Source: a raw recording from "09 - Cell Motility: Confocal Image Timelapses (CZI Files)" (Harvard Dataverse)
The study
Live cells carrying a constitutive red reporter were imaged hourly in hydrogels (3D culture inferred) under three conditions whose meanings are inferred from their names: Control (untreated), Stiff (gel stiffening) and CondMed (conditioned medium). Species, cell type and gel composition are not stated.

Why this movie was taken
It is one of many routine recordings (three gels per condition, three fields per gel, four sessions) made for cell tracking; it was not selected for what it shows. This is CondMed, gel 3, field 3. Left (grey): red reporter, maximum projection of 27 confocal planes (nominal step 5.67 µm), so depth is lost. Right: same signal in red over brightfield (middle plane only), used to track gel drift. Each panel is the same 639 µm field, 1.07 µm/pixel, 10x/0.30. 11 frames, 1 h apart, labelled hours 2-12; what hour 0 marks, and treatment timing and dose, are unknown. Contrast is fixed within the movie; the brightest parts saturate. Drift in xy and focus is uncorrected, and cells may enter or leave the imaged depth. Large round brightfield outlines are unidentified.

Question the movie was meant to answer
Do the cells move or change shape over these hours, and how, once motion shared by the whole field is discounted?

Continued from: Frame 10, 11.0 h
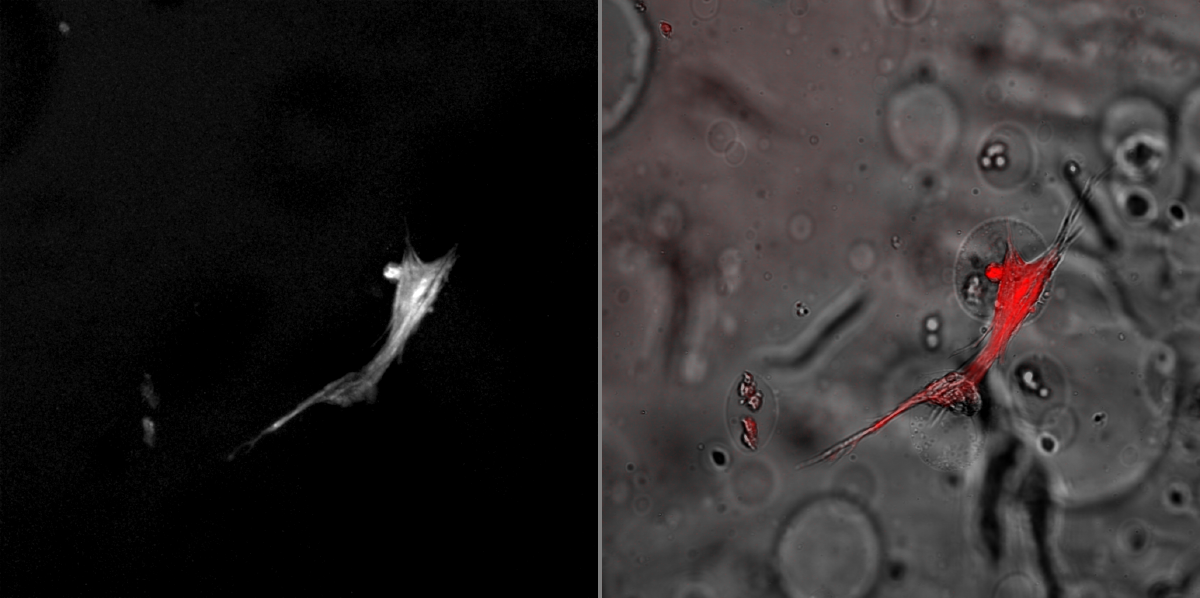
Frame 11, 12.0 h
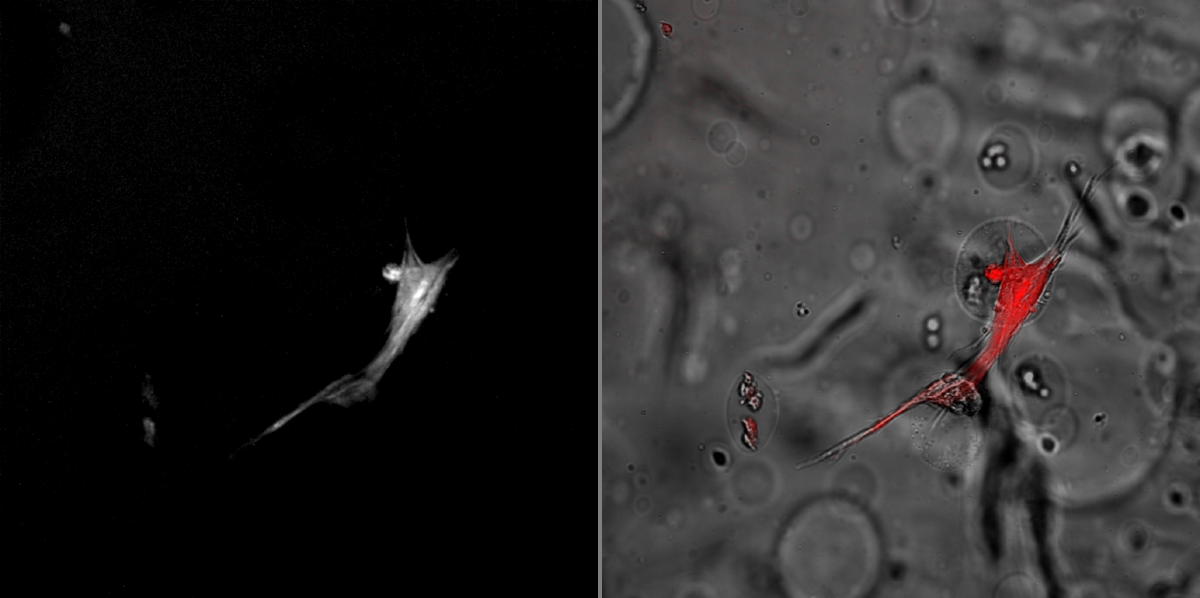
The cell refills its second horn while draining reporter elsewhere, ending the recording anchored and without net migration. The horn's thin strand becomes a fuller, continuous spike reaching about the same tip, even though the background and the distant clumps are dimmer this hour. Cytoplasm or cytoskeleton has therefore probably moved into the thread left at 9 h, which supports the idea that it kept its grip on the gel, although a small depth shift could also brighten it.

The lower swelling loses about a third of its remaining reporter, far more than the upper body, and the signal now runs in thin strands with a dark gap between them, while its brightfield outline stays. The upper main process draws its reporter back another 5 µm or so into two blunt prongs, below a brightfield thread that stays extended. At the lower tip the pad fades and the inner side branch is lost in brightfield too; the main process keeps its brightfield tip. The field dims overall, so part of the loss at thin tips may be visibility.

The knob loosens into lobes again without travelling far, so its nature stays unresolved. The dark out-of-focus body remains a long bar. Over these ten hours the cell repeatedly fills and empties side processes around a stable, probably tensed body. Whether conditioned medium causes this cannot be judged from this field alone.

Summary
An elongated, mesenchymal-looking cell, or possibly a joined pair, holds a nearly fixed, probably tensed axis in its gel while filling and emptying its thin extensions. Such cells generally balance actin-driven extension against actomyosin contraction through adhesions, but none of these was labelled here.

Reporter fills the second horn along an existing brightfield fibre, most clearly at 5 h. It collapses to a forked stub at 9 h, returns as a thin strand at 10 h, and is fuller at 12 h. Lower side branches fill at 6 h, empty by 7 h, partly reappear at 9 h and carry an end pad again at 11 h. The flank knob alternates between compact and lobed forms, and may be blebs or attached debris.

Slower changes run beneath these cycles. Reporter withdraws from the upper main process by roughly 25-30 µm between 4 and 10 h, while the brightfield thread ahead of it advances by about 35 µm between 5 and 12 h. The lower swelling begins to dim at 6 h and keeps only about a third of its 2 h reporter at 12 h, although its brightfield outline stays and the upper body loses only about a tenth. Nearby, a dark, reporter-free, out-of-focus body moves and elongates from about 28 to 105 µm.

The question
The movie answers this partly. The labelled cell changes shape clearly but does not visibly migrate. From 2 to 12 h its body stays beside the same gel features, and the distant clumps indicate only about 4 µm of shared drift. Horn filling (5 h), collapse (9 h) and refilling (10 to 12 h), with the lower branches emptying (7 h) and refilling (11 h), show local extension and withdrawal of cell contents. The dark body is the only object that travels, by roughly 70 µm between 2 and 10 h, but it is not shown to be a cell. Motion in depth, changes faster than an hour and the effect of conditioned medium cannot be judged from this field. In one untreated control field a cell also lost reporter from a long process that stayed visible in brightfield, so such loss is not specific to conditioned medium.

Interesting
1. The upper main process and lower swelling lose reporter while their brightfield outlines remain (2, 7, 10 and 12 h). Cytoplasm may be draining from still-attached structures. I am moderately confident of the loss, since the distant clumps stay bright between 2 and 10 h, but a depth shift could contribute: in another conditioned-medium field whole cells faded while their outlines stayed. Membrane and cytoplasmic markers imaged in full depth would test this.

2. The second horn and the lower side branch both refill along nearly their former lines (6, 7, 9, 11 and 12 h). Retained fibres, or tracks in the gel, may guide this. The reversal is fairly certain, the mechanism speculative. Imaging adhesions and embedded beads every few minutes, then cutting a fibre by laser, would test it.

3. The dark body is round at 2 to 4 h, elongates at 5 h, folds into a V at 6 h and unfolds into a bar by 7 to 10 h. Its continuous movement and reshaping suggest a second cell spreading outside the imaged depth, and lack of reporter does not exclude that. A gel fold or a tilting rod is possible. Brightfield stacks with a membrane dye, and cell-free gels, would distinguish these.

